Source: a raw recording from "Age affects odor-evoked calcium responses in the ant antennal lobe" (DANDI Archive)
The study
The authors image the antennal lobe of living clonal raider ants (Ooceraea biroi) while giving five general odorants, two alarm pheromones or paraffin oil solvent, at 3% or 48%, to ask whether odour coding differs between young, nurse-like ants (about two weeks old) and older, forager-like ants (about two months old).

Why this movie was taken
It is one recording of many, not chosen for what it shows: an 18-day-old worker (ant4, 20 January 2023) given 48% ethanol, a general odorant, triggered from 2.4 to 7.4 s. GCaMP6s in Orco-positive olfactory sensory neurons reports calcium in their axons in the glomeruli (two-photon). Right lobe; up is lateral, right is anterior, though the picture may be rotated or mirrored. Top row: mean of 4 planes 25-70 µm deep; bottom: 4 planes 85-130 µm deep; glomeruli outside these are missed. Left: fluorescence, contrast set per row. Right: dF/F against the first 3 volumes (dark grey none, brighter a rise, black a fall). 40 volumes, 1.21 s apart, 0-47.18 s; 0.385 µm per pixel. Planes are aligned in x and y only, so depth shifts can cause flicker or lobe-wide mottling; bleaching is uncorrected.

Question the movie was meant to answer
Does calcium in the glomeruli change when ethanol is given, and if so where, when and in which direction?

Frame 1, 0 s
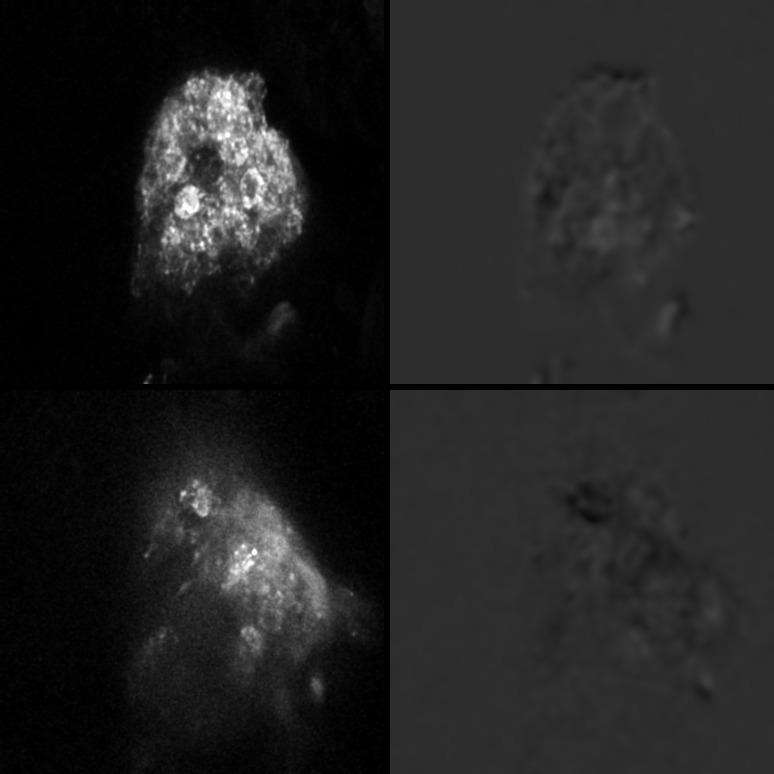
The ant's antennal lobe is the first relay for smell. Olfactory sensory neurons in the antenna send axons here, where axons of neurons sharing a receptor are thought, as in other insects, to converge on one glomerulus. Odorant receptors form cation channels with Orco. Odour binding depolarises the neuron, spikes reach its terminals, and calcium enters and drives transmitter release onto projection neurons and local interneurons, which are unlabelled here. GCaMP6s therefore reports sensory input, and 48% ethanol will test which glomeruli gain or lose calcium.

The lobe is at rest, more than 2 s before odour. In the shallow planes, Orco-positive terminals fill tightly packed glomeruli. Some are bright throughout and one is a bright ring around a dim core, as if its terminals concentrate in the rim. The dark gap among them probably holds little or no labelled axon. Deeper, a few granular clusters stand out from haze. Resting brightness reflects indicator amount and terminal density as well as calcium, so it does not identify active glomeruli.

dF/F is nearly flat, as expected of a volume that helps define its own baseline. One deep, lateral cluster sits slightly low; a small depth shift or spontaneous fluctuation could explain it, but ethanol cannot.

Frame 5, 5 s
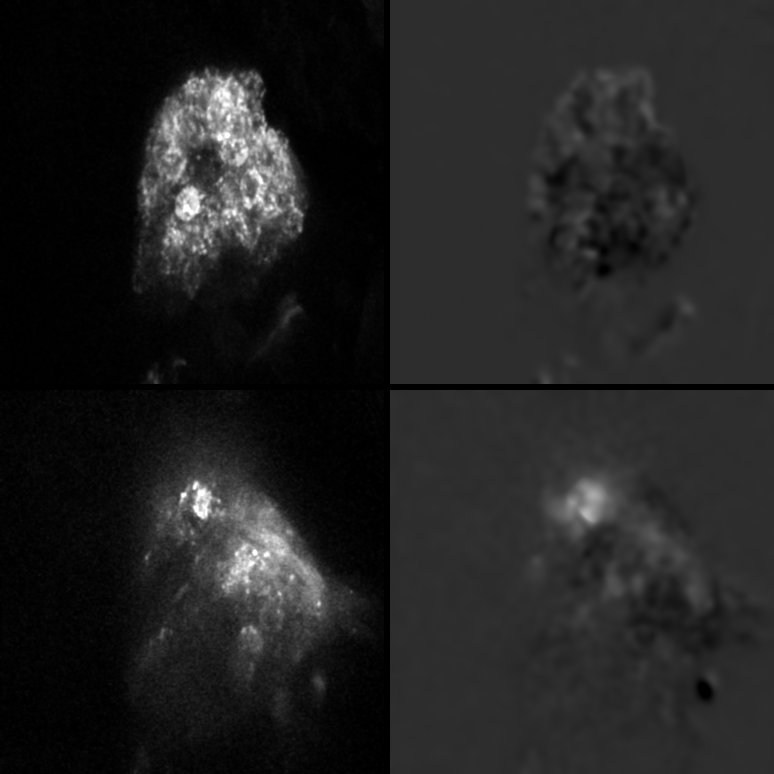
Calcium is now rising in the axon terminals of one lateral glomerulus in the deep planes, or in a small group there, so ethanol has probably reached the antenna and excited the neurons projecting to it. The cluster showed only a faint rim through 3.6 s, then its whole interior brightened by 4.8 s while its granular outline stayed in place. A depth shift alone fits poorly, because its neighbours changed little in that step. The lag after the trigger probably combines odour travel, spiking and slow GCaMP6s kinetics. The glow around it may be scattered light or adjoining terminals.

The faint rim had appeared by 2.4 s, too early to credit to ethanol, and probably continues the baseline fluctuation seen at 0 s.

Elsewhere there is no convincing response. The shallow glomeruli show mottling that began before odour, and the ring-shaped one has changed outline, suggesting movement in depth. The small deep medial structure was already dimming by 2.4 s, so its fall is not good evidence of inhibition.

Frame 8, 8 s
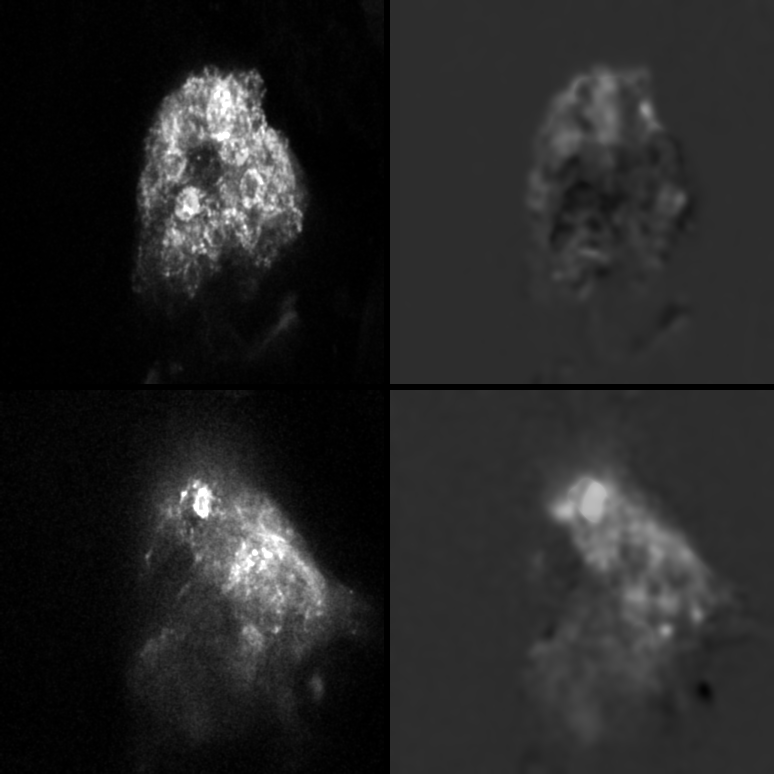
Ethanol-excited sensory axons keep calcium high in the deep lateral glomerulus, and input is now reaching others. Its brightest part climbs to roughly 85% above baseline by 6.0 s and stays there through 8.5 s; continued firing would sustain it, and after the trigger ended lingering odour and slow GCaMP6s decay could hold it up. A smaller patch on its presumed posterior side rises over the same step, probably a second glomerulus or another lobe of the first.

Shallow terminals respond too, across the lateral third of the lobe: the rise is distinct from 6.0 s, reaches 20-25% in a large oval glomerulus by 7.3 s and holds at 8.5 s, while the rest stays near baseline. Two ants showed a lateral rise like this at about the same time in other ethanol trials, one of them this ant, so movement alone is an unlikely cause.

Deep down, a weak anterolateral rise builds from 4.8 s, then much of the deep lobe brightens in one step at 8.5 s. Resting structures stay about as well matched over this step as over its neighbours, and a second trial from this ant built a similar pattern. Slower input to many glomeruli is therefore probable, although some depth movement continues. Small central losses do not establish inhibition.

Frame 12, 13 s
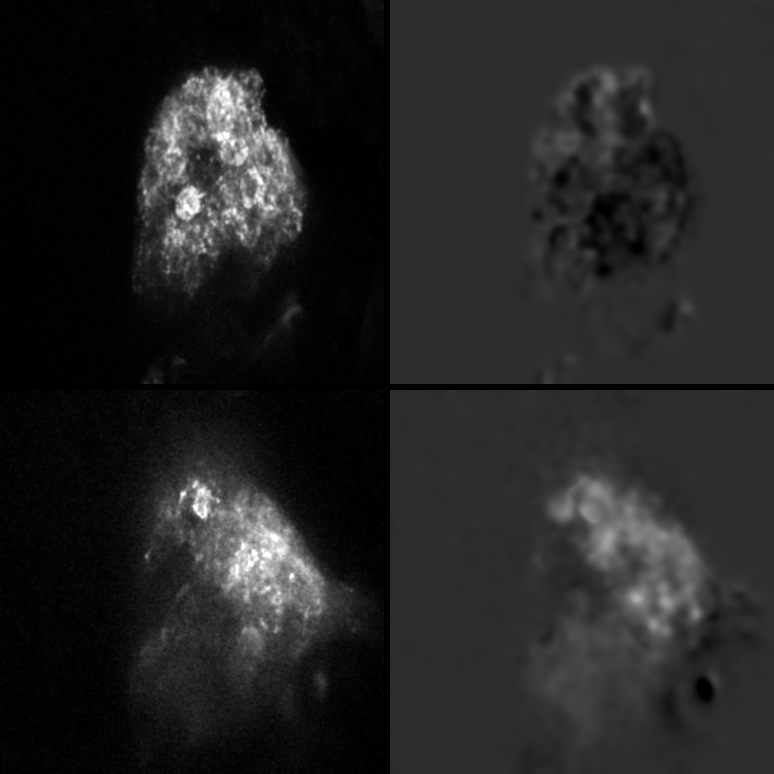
The axons of the deep lateral glomerulus are losing the calcium they gained during ethanol. Its dF/F is still high at 9.7 s, drops clearly by 10.9 s and by 13.3 s is about half its peak, roughly 40% above baseline and close to its now-raised neighbours. As ethanol clears, the neurons probably fire less and their terminals pump calcium out; slow GCaMP6s unbinding would stretch the fall over seconds, and adaptation may contribute. The smaller posterior patch falls almost in step with it.

The shallow lateral rise fades as well, from about 15% to 3%, so it was also a transient near the pulse. The broad deep rise runs later: it peaks at 9.7-10.9 s, over 2 s after the trigger ended, and has only begun to fall. Many glomeruli excited more slowly, or odour lingering at the antenna, could explain the delay. In a second trial from this ant the same region also peaked late and more strongly, which favours slow input over a lasting depth shift.

Movement certainly continues: a deep ring-shaped profile is sharpest at 12.1 s and blurs by 13.3 s. Shallow central losses deepen overall, but a medial patch turns positive at 12.1 s and negative again one volume later, too erratic to establish inhibition; bleaching may add to the loss.

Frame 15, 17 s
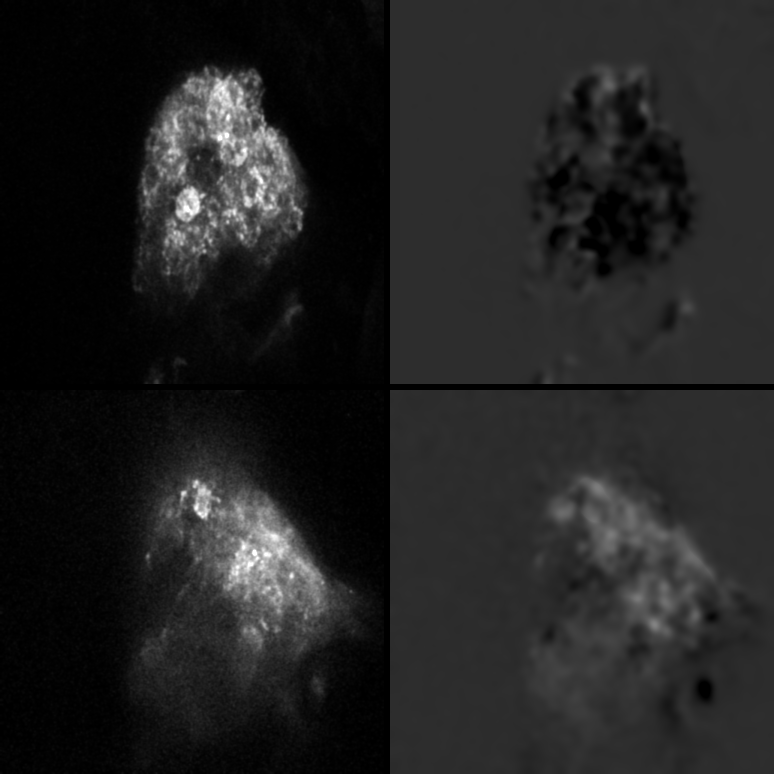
Calcium is probably subsiding across the deep sensory terminals, well after the pulse ended. The broad anterolateral rise weakens gradually from 13.3 to 16.9 s but stays above baseline, and the lateral glomerulus no longer stands out from it. The smaller posterior patch, which had lagged, fades too. Less spiking, calcium extrusion and slow GCaMP6s unbinding could all contribute.

The tissue moves at 15.7 s: a streak outside the shallow lobe shifts, and a sharp line appears along the deep lateral edge. By 16.9 s the streak is back where it was at 13.3 s, so those two volumes are a fairer comparison. The deep fall between them therefore slightly favours a slow, weak input over a lasting depth shift, though it cannot prove one.

Between the same volumes the shallow terminals lose signal across most of the lobe, after partly recovering in the centre at 15.7 s. A loss this widespread fits bleaching or residual depth change at least as well as inhibition by ethanol, and bleaching may also exaggerate the deep decline.

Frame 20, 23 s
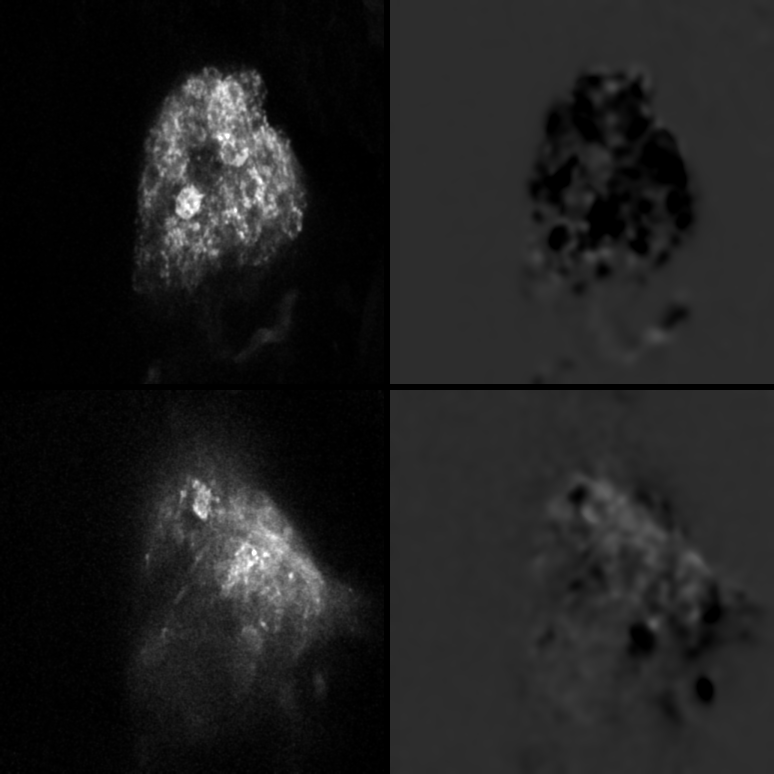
Residual calcium in the deep sensory terminals is probably still draining back toward rest, about 15 s after the pulse, but tissue movement now accounts for much of the change from volume to volume. The broad anterolateral rise jumps at 18.2 s, drops at 19.4 s, returns in much the same pattern at 20.6 s and drops again. With no odour being given, a repeated switch that also brightens the medial haze fits the lobe shifting between two depths better than bursts of firing. Beneath these jumps the low volumes still decline, from about 17% above baseline along the anterolateral edge at 16.9 s to 5% at 23.0 s, as a slow response fading would, though bleaching would lower them too.

Part of the lateral glomerulus darkens below baseline and stays dark in both states. An after-response dip in its axons is possible, but bleaching or displaced terminals fit equally well. The deep medial loss vanishes at 20.6 s and then returns, so it is not evidence of inhibition. Shallow losses spread along the anterior edge, probably with bleaching and movement contributing.

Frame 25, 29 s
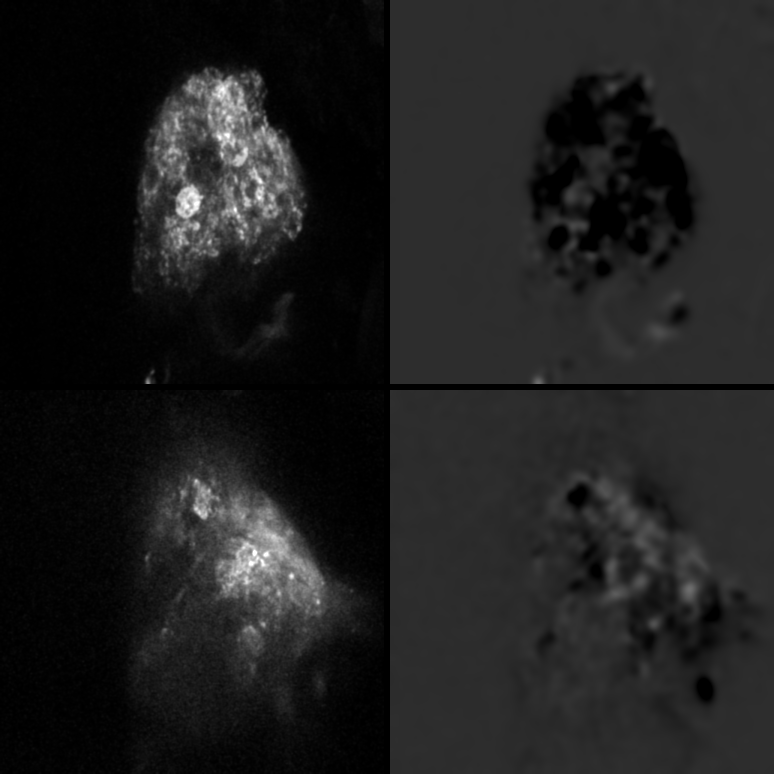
No new ethanol response appears about 22 s after the pulse, and the sensory terminals are probably near rest. The deep signal jumps at 24.2 s, falls, partly returns at 26.6 s, falls again and recovers weakly at 29.0 s. The medial haze brightens at 24.2 s, and a streak outside the shallow lobe changes shape over these volumes, so the tissue is probably still moving in depth. Muscle or haemolymph pumping might drive this, but 1.21 s sampling could miss its true rhythm.

Both the high and low volumes trend downward, and by 27.8 s the low ones lie at or slightly below baseline. The last of the slow deep response could account for the earlier part of this decline, but calcium returning to rest cannot carry the signal below its starting level, so bleaching or drift probably contributes.

The loss at the lateral glomerulus persists through every jump and grows darker by 27.8-29.0 s. That makes flicker unlikely, but its continued deepening suits bleaching or drift better than a brief after-response dip. The widespread shallow losses also persist and deepen slightly, without establishing inhibition.

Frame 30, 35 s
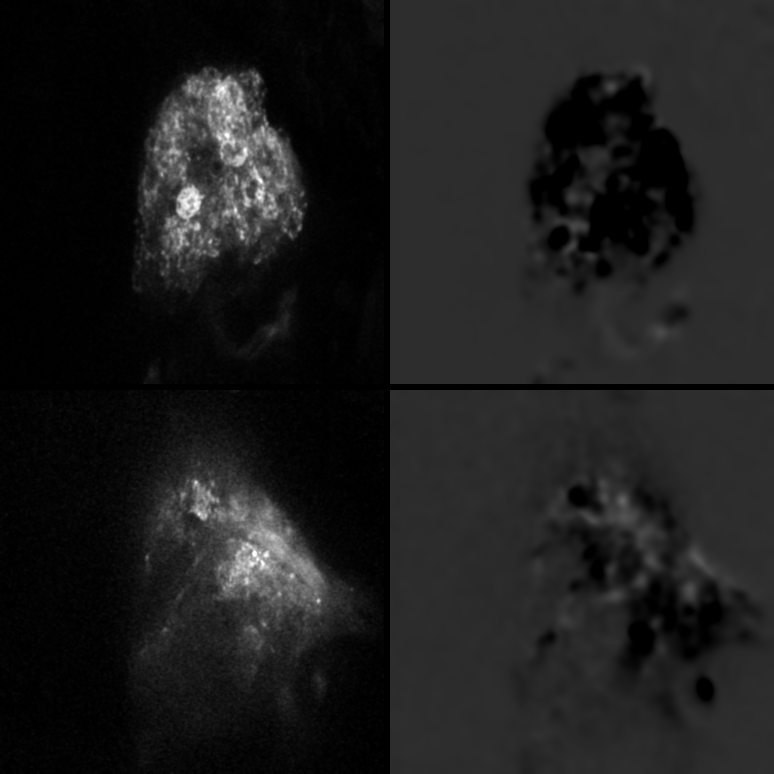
The sensory terminals show no new ethanol response about 28 s after the pulse, and tissue movement, probably with slow bleaching, explains most of what still changes. Around the deep medial structure, signal falls sharply at 32.7 s, partly returns with a bright rim at 33.9 s and falls again at 35.1 s. Inhibited axons could not easily lose and regain calcium that fast with GCaMP6s. A thin bright line along the anterior edge also comes and goes, as expected if the lobe shifts across the imaged planes.

The lateral glomerulus keeps its loss, but the dark patch now changes little in extent. It lies on the posterior side of the axon cluster, where a few granular terminals have dimmed, while the larger anterior part stays within a few per cent of baseline. So uneven a loss argues against a dip shared by all its axons. Displaced terminals or a separate posterior unit would fit, and clipping could hide a further fall at the darkest point.

Shallow losses remain widespread and merge slightly. They still do not establish inhibition.

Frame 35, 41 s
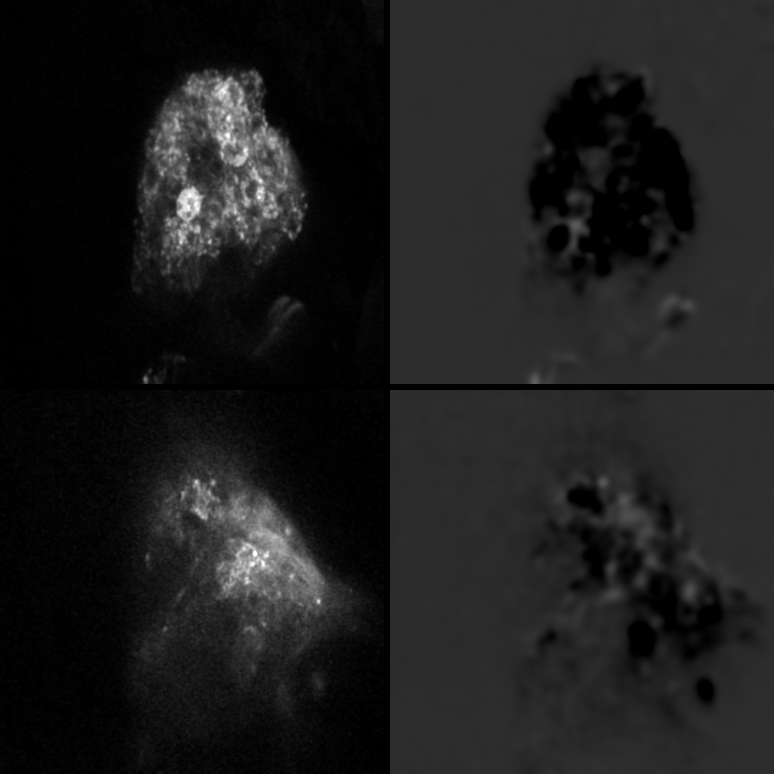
No new ethanol response appears about 34 s after the pulse, so the sensory terminals are probably near rest while the tissue keeps moving. The streak outside the shallow lobe takes a folded form at 37.5 s, loses it over the next two volumes and regains it at 41.1 s.

Those two similar volumes are the fairest comparison, and between them the lateral glomerulus's loss grows: from 38.7 s it spreads anteriorly from the posterior side over more of the axon cluster, roughly doubling in area. Loss within the territory that responded weakens the case for displaced posterior terminals alone. Slow bleaching, depth drift or lower calcium remain possible, but a spread this late is hard to credit to ethanol.

Shallow losses stay widespread but spare parts of the lobe, including much of its brightest round glomerulus, which is only about 10% down. Uniform bleaching cannot explain that pattern alone, and depth drift probably contributes.

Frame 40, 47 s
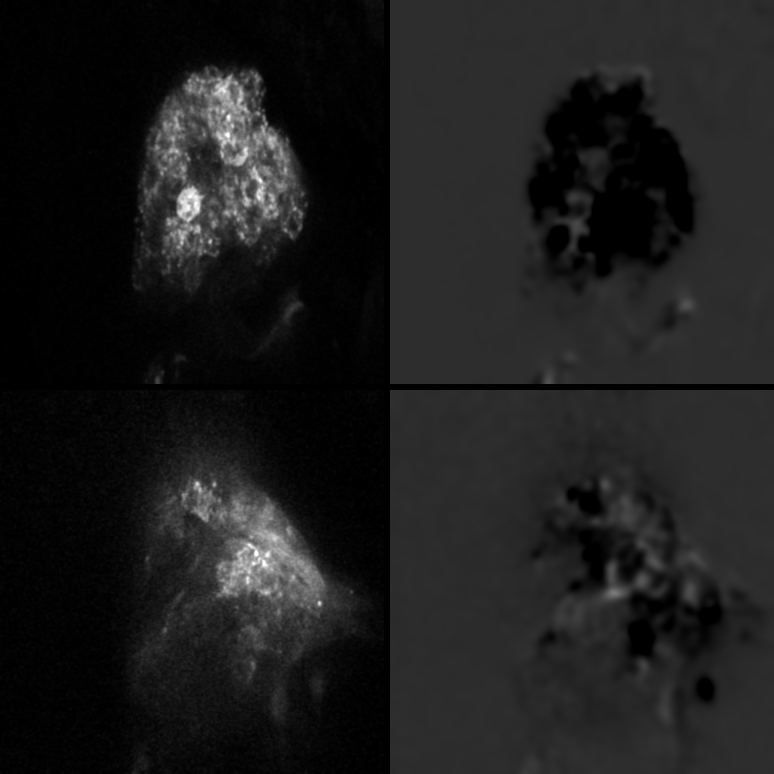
The sensory terminals end the recording with no second response, about 40 s after the pulse, while the tissue keeps moving. Deep losses widen anteromedially at 43.6-44.8 s, then partly reverse. At 47.2 s a bright crescent appears in one step along the posteromedial edge of the larger, central axon cluster. A rim-only gain alongside continuing losses fits shifted terminals better than odour input to the whole glomerulus.

The lateral glomerulus's loss halves in area at 43.6 s, then widens again to nearly its former extent and ends as two lobes. The one-volume retreat shows that movement alters its outline, but the loss itself persists, as bleaching or drift would allow. Central shallow losses open and re-merge similarly, on top of a slow decline. A comparable shallow decline in another ant that showed no clear ethanol response suggests bleaching or drift rather than inhibition.

Overall, the best-supported response is a calcium rise in one deep lateral glomerulus or small group from 4.8 s. A weaker shallow lateral rise from 6.0 s and a slower, broad deep rise peaking near 10 s are probable, because a second ethanol trial in this ant repeats both. Inhibition remains unproven, and without a solvent comparison ethanol cannot be separated from airflow.

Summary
Olfactory sensory neurons carry odour signals from the antenna to the antennal lobe. Spikes let calcium into their terminals, driving transmitter release, so GCaMP6s here reports sensory input rather than the lobe's output.

Before odour, dF/F was nearly flat, with small fluctuations. By 4.8 s, during the pulse, calcium rose in one deep lateral glomerulus or small group. Its brightest part reached roughly 85% above baseline at 6.0-8.5 s, fell to about half of that by 13.3 s and neared baseline by about 22 s. A smaller posterior patch rose and fell with it. Shallow lateral glomeruli rose by 15-25% from 6.0 s and faded by about 13 s. A broad deep rise began weakly at 4.8 s, stepped up at 8.5 s, peaked at 9.7-10.9 s and decayed over the next 10 s or more. The differing time courses suggest fast input to a few glomeruli and slower input to many.

From about 18 s, the deep signal jumped between volumes, probably because tissue moved in depth. Shallow losses had become widespread by 16.9 s and deepened, probably from bleaching and drift. No second response appeared by 47 s.

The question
Yes for a rise, at the time of ethanol; no for a proven fall. Calcium rises clearly in one deep lateral glomerulus or small group: absent at 0 s, clear from 4.8 s, strong at 8.5 s and still about 40% above baseline at 13.3 s. Timing, restricted location, a stable granular outline and a repeat in a second ethanol trial of this ant support a real response.

The shallow lateral rise and the broad deep rise are probably real too. Both recur in that second trial with similar patterns, and the deep step at 8.5 s came without unusual movement. Their exact size is uncertain because the tissue moves. Another ant given the same ethanol showed no clear rise, so the pulse does not produce it in every recording.

Losses at 23, 35 and 47 s do not establish inhibition, since they persist or deepen long after odour, and a similar shallow decline occurs in the ant without a clear rise. No solvent trial was available to separate ethanol from airflow, and other depths were not sampled.

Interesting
1. Input has at least two time courses. The lateral glomerulus rises early in the pulse, whereas most of the deep lobe peaks over 2 s after it ends; in a second trial of this ant that late rise was larger. Weakly sensitive receptors, slow odour clearance or sensitisation by an earlier trial could explain this; depth movement could distort it. Confidence: moderate that it is neural, low on cause. Test: randomised ethanol and solvent trials with odour concentration measured at the antenna.

2. The lateral cluster may contain more than one functional unit. At 8.5 s its anterior part gains most calcium, while the loss at 23-35 s lies mainly posteriorly and later reaches the responding part. The posterior patch follows the main response to about 12 s and was not a clearly separate patch in the second trial. Two glomeruli, scattered light or movement could explain this. Confidence: low. Test: repeated trials with finer depth steps, a structural reference dye and glomerular reconstruction.

3. The shallow dark gap stays dim throughout, with about a third of the lobe's average signal, and a similar central gap appears in another ant. It probably holds few Orco-positive axons: a central fibrous region among the glomeruli, a glomerulus supplied by Orco-negative neurons, a tract or a trachea. Confidence: moderate that labelling is sparse, low on identity. Test: synapsin and GCaMP staining of the same lobe, with antennal-nerve backfills to reveal unlabelled sensory axons.

